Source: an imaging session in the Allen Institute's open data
# Six motor cortex cells mark the steps to a reward, and the neuron wired to the spout is not among them

A thirsty mouse under a microscope earned water on 67 of 76 trials, apparently by using one neuron in its motor cortex to pull a spout to its mouth. Yet that neuron's large bursts supplied about 1% of the drive. Its standing brightness was enough to move the spout, which crept in on nearly every trial whatever the cell did.

The session therefore shows something other than what it was built to show: how the upper layers of motor cortex behave when a reward approaches by itself. Two cells became active halfway through the approach. Two more burst as licking began, and another two carried on through it. These six were already active together before the task, most of all when the mouse seemed to move. Reaching with the tongue also shifted the brain by about 3 µm, which dimmed the controlling neuron. By licking early, the mouse delayed its own water.

## The circuit and the task

Layer 2/3 of motor cortex is a place where sensation and movement meet. Other work shows that the whisker part of motor cortex receives dense input from touch cortex and helps start whisking (Sreenivasan and colleagues, Neuron, 2016). Cells in the tongue and jaw part encode the direction of a lick (Mayrhofer and colleagues, Neuron, 2019).

A brain-computer interface asks whether this network can raise the activity of one arbitrary member, the conditioned neuron. In the published version of the task, that neuron's activity roughly doubled within 40 trials, and its brief bursts moved the spout in rapid advances (Daie and colleagues, bioRxiv preprint, 2026).

Here, 48 hand-picked cells were imaged 58 times a second, 150 µm deep in the primary motor cortex of a three-month-old male. The mouse carried a Cas9 transgene. The records name no calcium indicator or gene edit, so the cell types are unknown. Water restriction had begun nine days earlier, which suggests an early stage of training.

After 105 s of rest and a brief first block, the main task ran for about 15 minutes. A tone opened each trial. The spout then advanced at a speed set by how far the conditioned neuron's fluorescence exceeded a threshold. If it covered 7 mm within 10 s, a lick released water. The spout then stayed at least 3 s, until the neuron's signal dipped, and withdrew just before the next tone.

The sizes of responses below are changes in total brightness, background included, so they understate the changes inside the cells.

## 1. The conditioned neuron moved the spout without having to burst

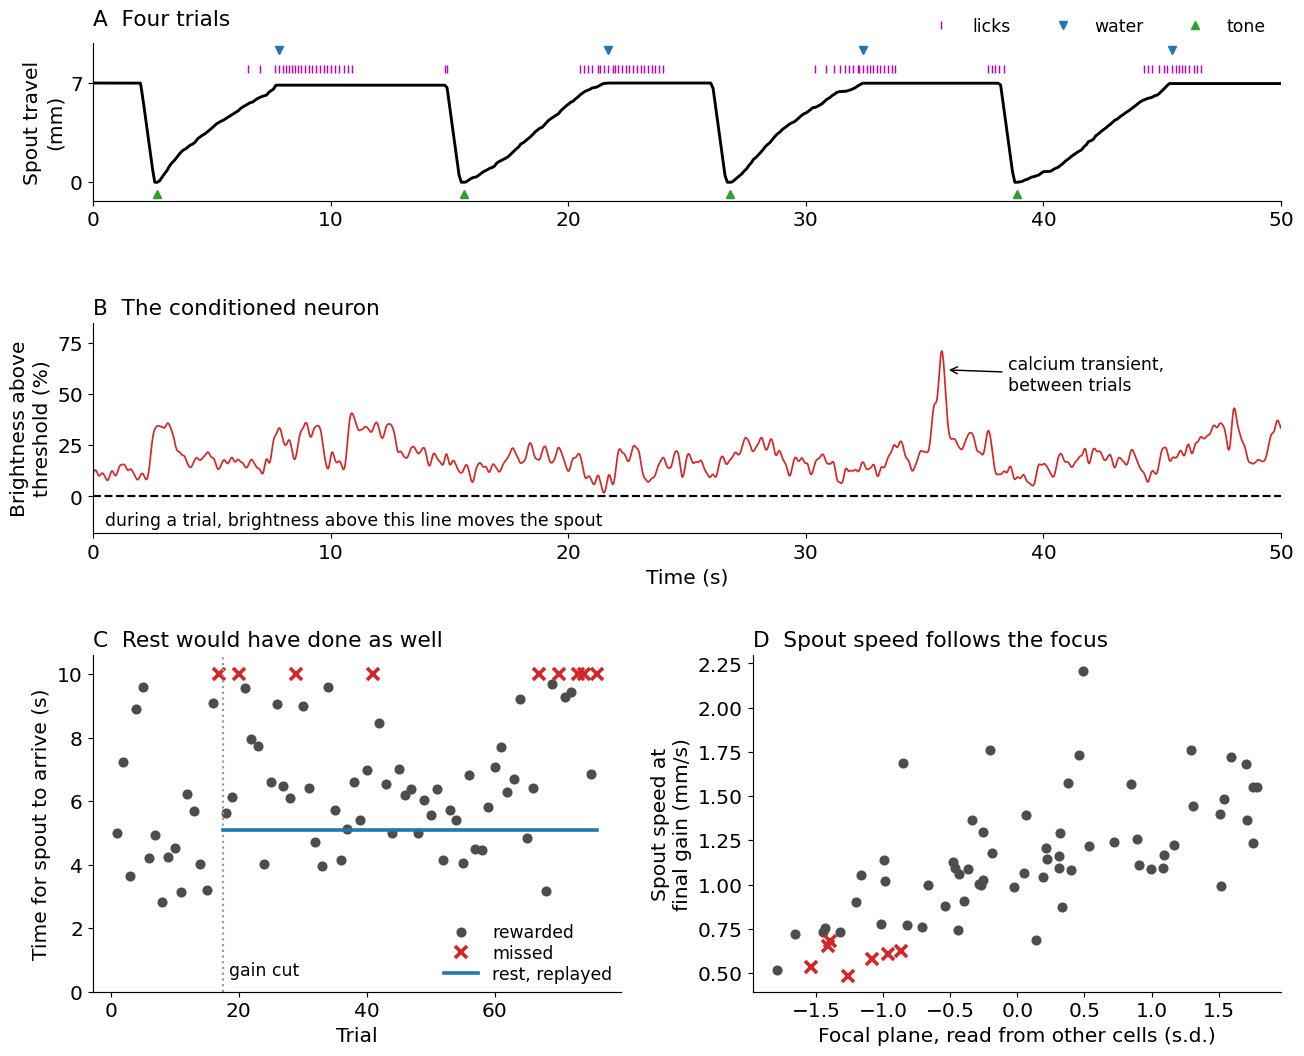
In the published task, the threshold sits at the neuron's median resting brightness. Here it was lowered after the first block, and sat 13% below the cell's median during the task. Apart from frame-to-frame noise, the cell was above threshold 98% of the time, and the spout advanced in smooth ramps (panels A and B). A cell frozen at that median would have delivered the spout in 6.8 s, well inside the limit.

The neuron was comparatively active. It produced 33 large calcium transients, the brief flashes that usually mark bursts of spikes. Only 10 fell within trials, which filled 55% of the time but waited for a low signal before starting. Just 8 of the 67 rewarded trials contained one. They supplied about 1% of the drive, or up to 3% with smaller transients included. The remainder came from standing brightness, which includes background and any steady firing.

At trial 18 the gain from brightness to speed was cut by 29%. The cell did not make up the loss, and the median trial lengthened from 4.9 to 6.5 s (panel C). The same cell's resting record, played through the harder rule, would have succeeded every time, in a median of 5.1 s. The whole field was about 4% brighter at rest, which probably explains that edge.

One result points the other way. With motion accounted for, the neuron's standing brightness rose 3% from the first 17 trials to the last 17, while the typical cell dimmed by 5%. But it rose as much between trials as within them, and three other cells rose more. This could be a slow increase in firing or an optical drift. It was not activity timed to the task.

There was probably little to learn from. Reward followed trials with bursts and trials without them, so it could hardly single out the inputs that make this cell fire.

## 2. Success and failure followed the focal plane

The strongest slow pattern in the population looked like a network switching between states. Some cells brightened, others dimmed, and the new arrangement held for seconds. But 52 of the 64 large switches came within a quarter of a second after one of the microscope's once-a-second position checks, against about a quarter expected by chance. Most ran opposite to the depth error it had just measured. They were almost certainly automatic refocusing, which brings some cell bodies into the plane and takes others out.

This pattern, read from 40 other cells, predicted spout speed (panel D). The correlation was 0.68 across the 70 trials with good tracking, and it accounted for 41% of the variation in held-out trials. Pairing focus with the wrong trials never gave more than 0.31.

All seven misses among those trials fell in the quarter with the least favourable focus. The other two misses came when the microscope lost track of the field. Five of the nine misses were in the last ten trials, which would ordinarily suggest a sated or tired animal. Yet once focus and position were allowed for, the conditioned neuron was about as bright then as in the successful trials before. Because the spout ran on a thin margin of standing brightness, a small optical change could decide a trial.

## 3. Reaching with the tongue moved the brain and slowed the reward

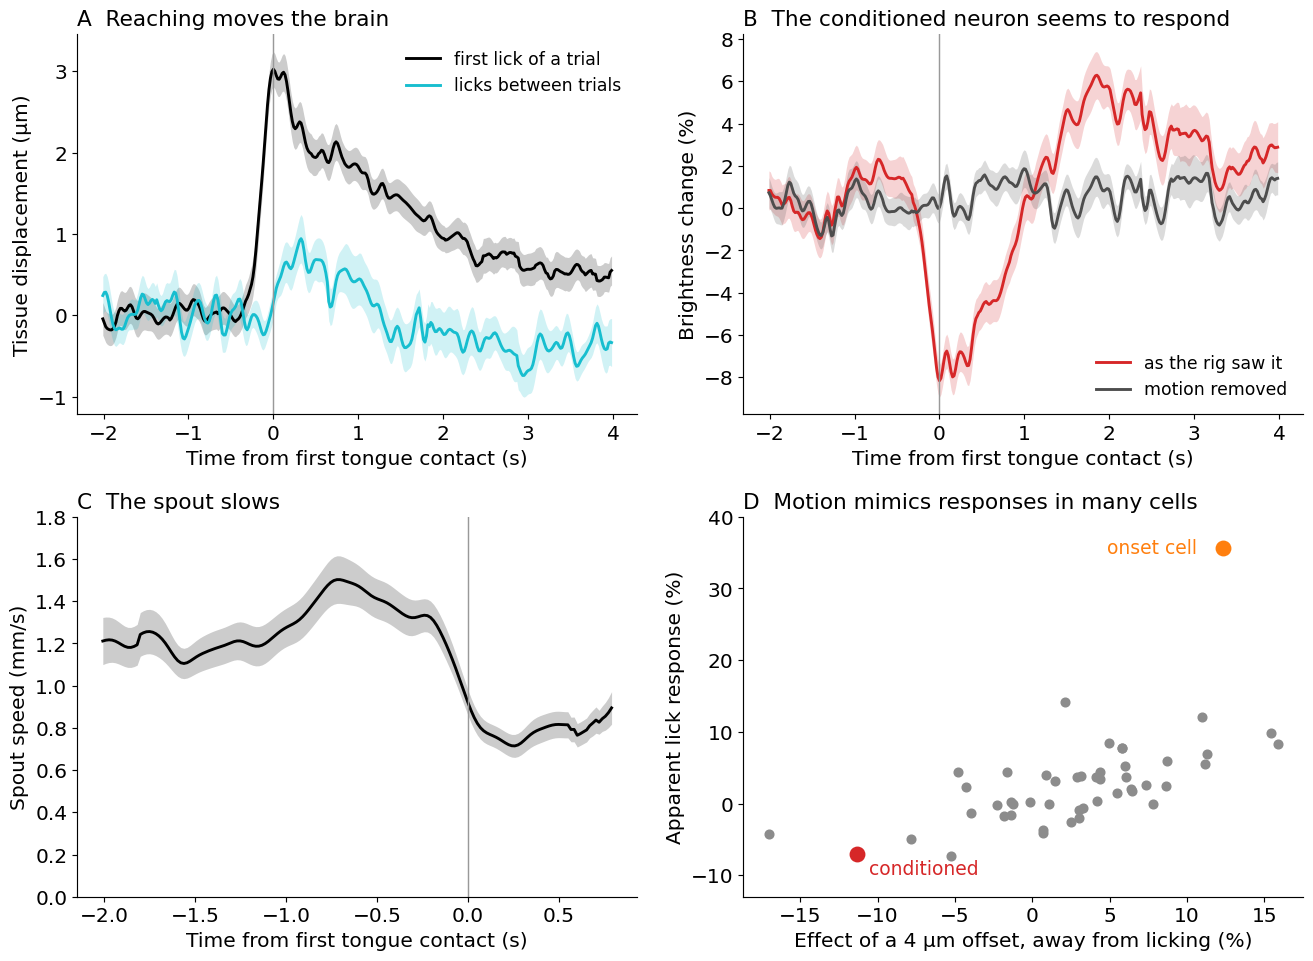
The mouse did not wait for the spout to arrive. Its tongue first made contact a median of 1.2 s before water, when the spout was still 1.05 mm short (standard deviation 0.35 mm). That moment ranged from 2.1 to 9.6 s after the tone.

With this reach, the tissue slid by an average of 2.9 µm within the image plane, in the same direction on 71 of 72 measurable trials (panel A). The slide was half complete 0.14 s before contact. The microscope's own tracker gave a similar size, 2.5 µm. Licking bouts between trials, with the spout already at the mouth, displaced the tissue by only 0.3 µm at contact and about 1 µm at their peak. The likely cause is the larger effort of a long reach, passed on to the skull and brain.

A few micrometres mattered. When the microscope shifted its measuring outlines by about 4 µm at moments without licking, the conditioned neuron's signal jumped by 11%. During the reach, the cell seemed to be inhibited by 7%. It then seemed to answer the reward with a 5% rise, as the tracker's late correction overshot the returning tissue. With motion removed, the inhibition vanished and only about 2% of the rise remained (panel B).

The spout obeyed the uncorrected signal. It slowed from 1.3 to 0.8 mm/s at the first lick, and was slower on 48 of the 59 trials that allowed the comparison (panel C). The cost was roughly 0.35 s per reward. The clearest influence the mouse had on this interface was mechanical, and it worked against the mouse.

Other cells' apparent lick responses also followed their sensitivity to displacement, with a correlation of 0.61 (panel D). Of 1,128 cell pairs, 314 seemed positively or negatively coupled beyond a correlation of 0.3. Only 20 remained once motion and field-wide brightness were removed. The results that follow use these corrected signals.

## 4. A few cells divide the lick bout between them

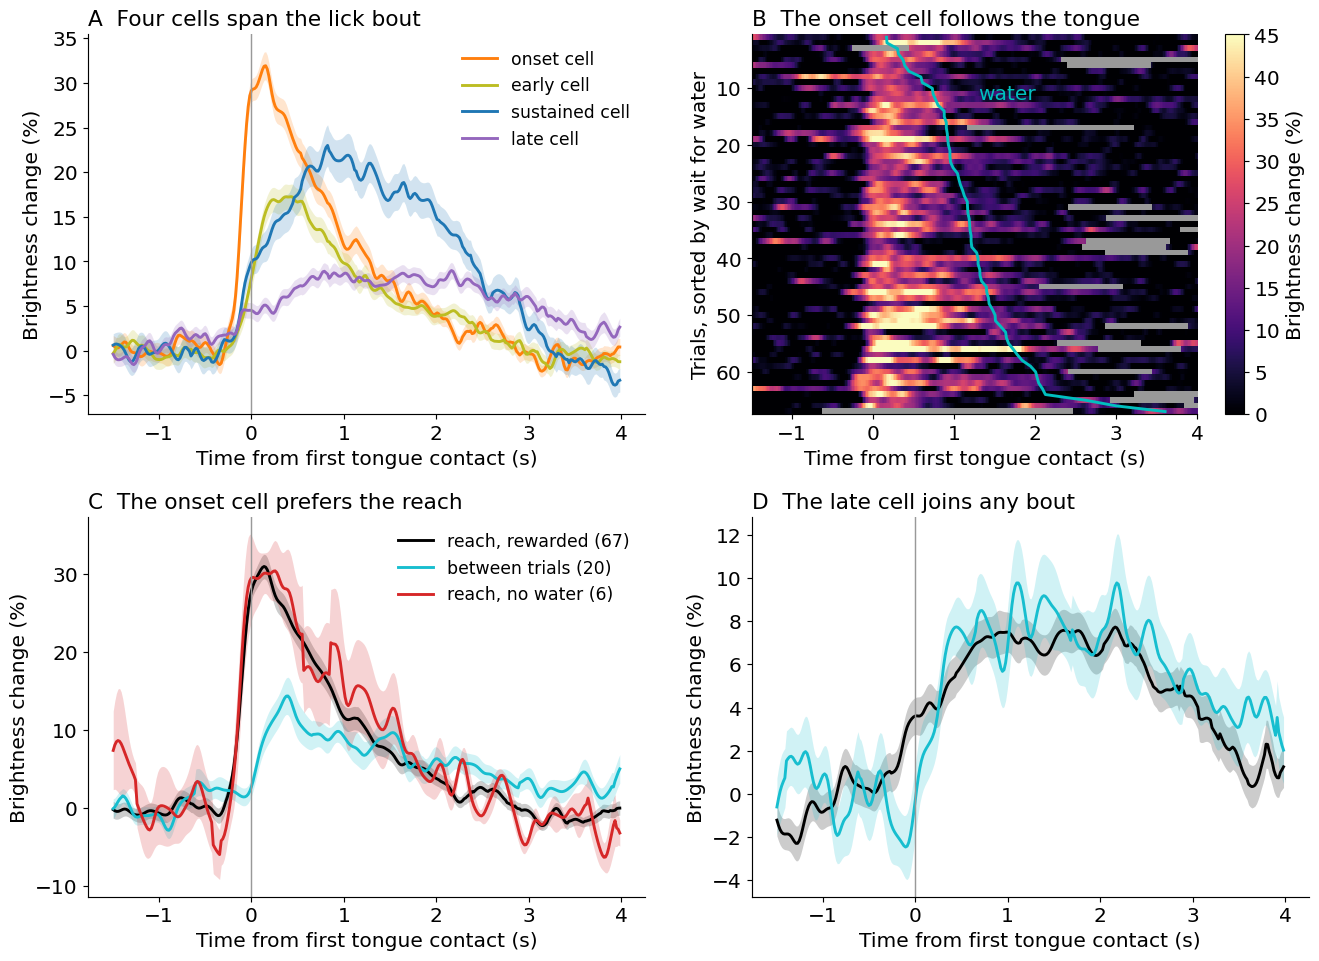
In the raw signals, 26 of 48 cells changed in the first second of licking by more than chance timing would allow. Eleven survived both the standard motion correction and a harsher one that probably removes some real activity. Eight of those brightened and three dimmed. Motion aside, the whole field held steady in that second and then dimmed by about 2%, so a diffuse glow from surrounding fibres does not explain the brightening.

The four strongest covered different parts of a bout that lasted about 3 s (panel A). An onset cell reached half its peak 0.10 s before the tongue touched, peaked at 31%, and fell back to half by 0.9 s. An early cell followed about 0.1 s behind it and peaked at 17%. A sustained cell climbed to 22% at 0.8 s and stayed above half until 2.3 s. A late cell held a plateau of about 8% until 3.2 s, roughly when licking stopped. The order in which the last two began is uncertain, but their longer duration held under both corrections.

These cells followed the action more than its outcome. The onset cell was locked to the first lick however long the water took to come (panel B; grey marks lost tracking). On four measurable reaches that brought nothing, the sustained and late cells still stood at 23% and 9% two seconds later, against 15% and 8% with water. For all four cells, knowing when water arrived explained less than 1% more of their activity in held-out trials.

A plausible mechanism is that the early pair receives a brief signal tied to starting the movement, while the later pair receives continuing input from the mouth or from movements that accompany licking. The order does not show that one cell drives the next. Nor does activity before contact prove a command, since the tongue is already moving by then.

The dimming cells are harder to interpret. The clearest lost about 10% of its brightness two seconds into licking, with or without water. That could be inhibition, or the shadow of a widening blood vessel.

## 5. The onset cell distinguishes a reach from an ordinary lick

The mouse also began 20 licking bouts between trials, with the spout close by. These were shorter, a median of 0.8 s, but began about as fast, with 3.4 contacts in the first 0.6 s against 3.1 during a reach. Yet the onset cell responded by only 9%, against 28% for rewarded reaches and 29% for six unrewarded ones (panel C). The late cell made no such distinction, at 8% against 7% (panel D). It outlasted even the briefest bouts by a second or more, so it may follow arousal or other movement as much as licks.

On 66 of 72 reaches the onset cell exceeded the level that it passed only 5% of the time while waiting. But its response faded from 32% in the first third of reaches to 18% in the last, while the other three lick cells changed little. The slide shrank too, from 3.5 to 2.5 µm, so the mouse may have been reaching less forcefully.

Motion is the obvious rival, because reaches also moved the brain more. But the cell's raw response was about four times what its sensitivity to displacement predicts. It grew only weakly with the slide (correlation 0.1 to 0.3), and was still 20% on the quarter of reaches with the smallest slides. Its preference also survived the harsher correction, at 18% against 7%.

One guess is that this cell belongs to a circuit for long, aimed tongue movements. Against a simple code for distance, its response did not grow with the remaining gap to the spout (correlation −0.05), although that gap varied little. It might instead signal the eagerness of a lick that is expected to bring water. Here the two always came together.

## 6. Two cells brighten as the spout passes halfway

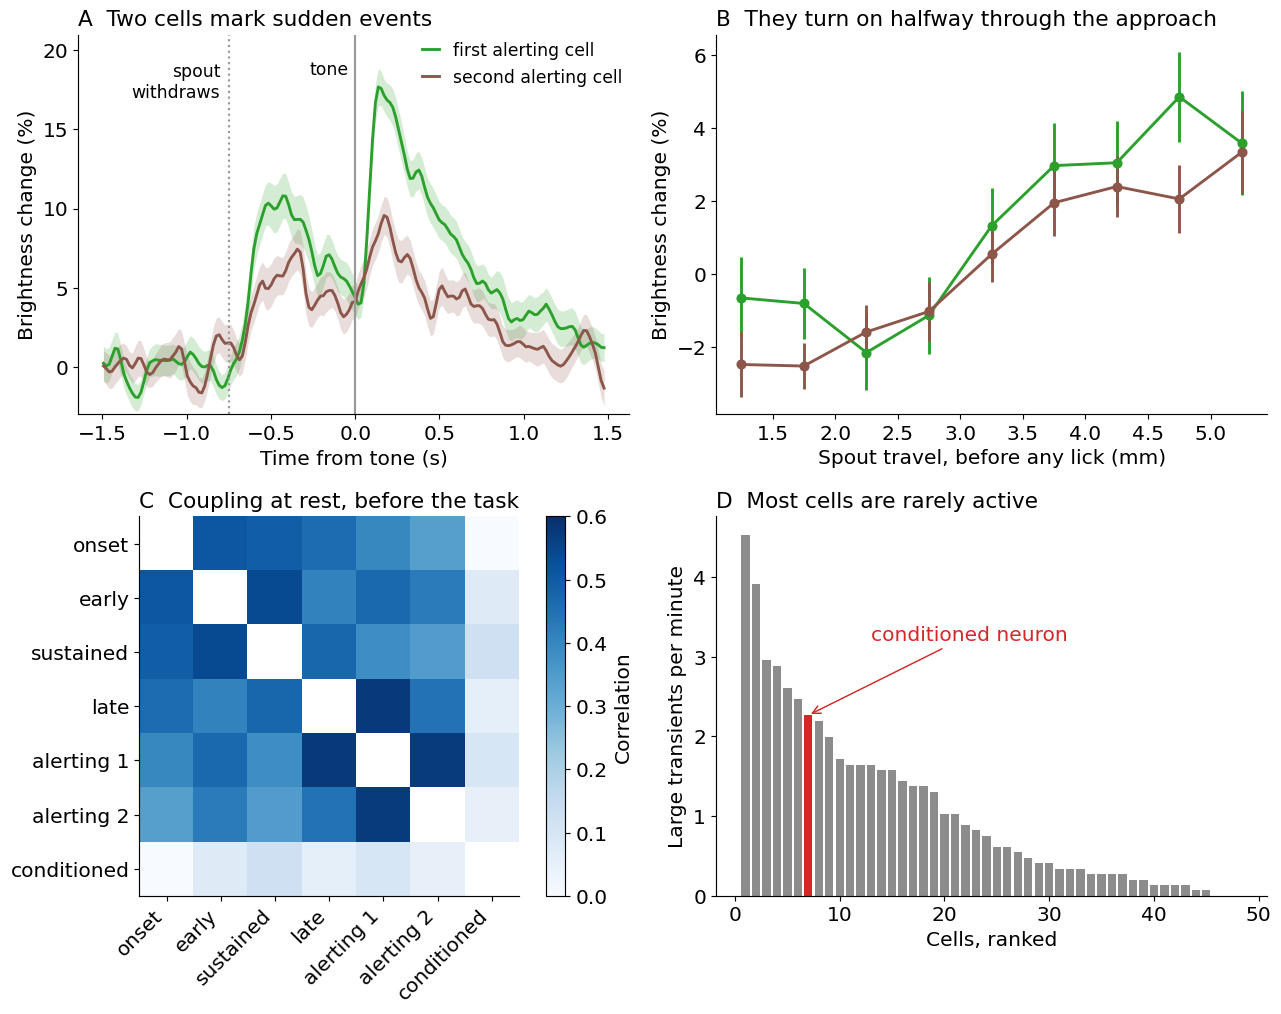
Two cells answered the tone most clearly, and I call them alerting cells (panel A). They brightened by 11% and 5% over their level just before it, reaching half their peak in about 0.1 s. The spout reversed direction then too, so sound may not be the only trigger. Both also answered the spout's sudden withdrawal, by 11% and 6%, within about 0.15 s. The conditioned neuron showed no clear rise to either event.

After the tone, the pair went quiet. They turned on again once the spout had travelled 3 to 3.5 mm, about 2 s before the first lick (panel B). They were 4 to 5% brighter beyond that point than before it, with an increase on 56 and 59 of the 76 trials. The onset and sustained cells rose too, by 2 to 3%. Position predicted 4 to 5% of the pair's moment-to-moment variation in held-out trials, and time since the tone predicted 1%. That hints at cells that sense the spout rather than count seconds, but the margin is uncertain.

The stronger alerting cell was also the only one with an appreciable signal tied to water itself. It rose by about 8%, peaking 0.8 s after delivery. That is far slower than its response to the tone, and might reflect swallowing or a change in facial movement.

In the published apparatus, a pole on the spout lets the whiskers feel its approach. My guess is that the halfway point is where the whiskers first meet the spout assembly, and that these cells follow whisker contact or whisking. A tone and a sudden withdrawal could both provoke whisking, which would explain all three responses with one cause. No face video was available to test this.

## 7. The six cells were already active together before the task

The four lick cells and two alerting cells were singled out by their behaviour in the task. In the earlier rest period they already rose and fell together (panel C). Their mean pairwise correlation was 0.46, or 0.34 under the harsher correction, higher than in any of 5,000 random sets of six. Three other cells joined them, at 0.3 to 0.5, but the conditioned neuron's correlation with the six was 0.06. The six did not share frame-to-frame noise, so they are not duplicate views of one cell.

The mouse was probably not still. The group brightened in about ten episodes, and its activity followed the jostling of the brain (correlation about 0.5). In the calmer half of the rest period, its coupling fell to about 0.3. Displacement alone would brighten some of the six and dim others, yet all rose together. A common input accompanying movement or arousal is the simplest explanation, so they need not be connected.

The task drew out differences within the group. Its three most strongly coupled pairs, also the strongest in the whole field, were onset with early (0.50), sustained with late (0.44), and the two alerting cells (0.40). Each pair kept a correlation near 0.3 after the average task responses were taken away, so they shared trial-to-trial fluctuations too. The link between the onset and sustained cells fell from 0.34 to 0.09, and was mostly a matter of both responding to licking.

Across the field, large transients were sparse (panel D). The 48 cells produced 757, against only 9 downward deflections of the same size. The median cell had 0.7 per minute, 27 cells had fewer than one per minute, and the ten busiest supplied 53%. A typical transient was a 25% rise, about 0.3 s wide at half height. Those of the onset, early and sustained cells were about twice as wide, as expected from longer runs of spikes. Single spikes were probably missed, so these rates are lower limits.

## What this session suggests

In this one mouse, a small set of motor cortex cells marked each step from the tone through the approach and the reach to drinking, perhaps by following the animal's own movements. The conditioned neuron lay outside that set and showed no sign of joining it within 15 minutes.

Other work suggests that learning this task reroutes preparatory activity, present before each trial, towards the conditioned neuron through changes in connectivity (Daie and colleagues). Well-timed signals that might have served were present here, above all in the alerting pair. My guess is that they went unused because the water came anyway. The session says little about whether this cortex could have learned. It does show that an 88% success rate can arise with almost no contribution from the bursts of the neuron that is supposed to be in control.

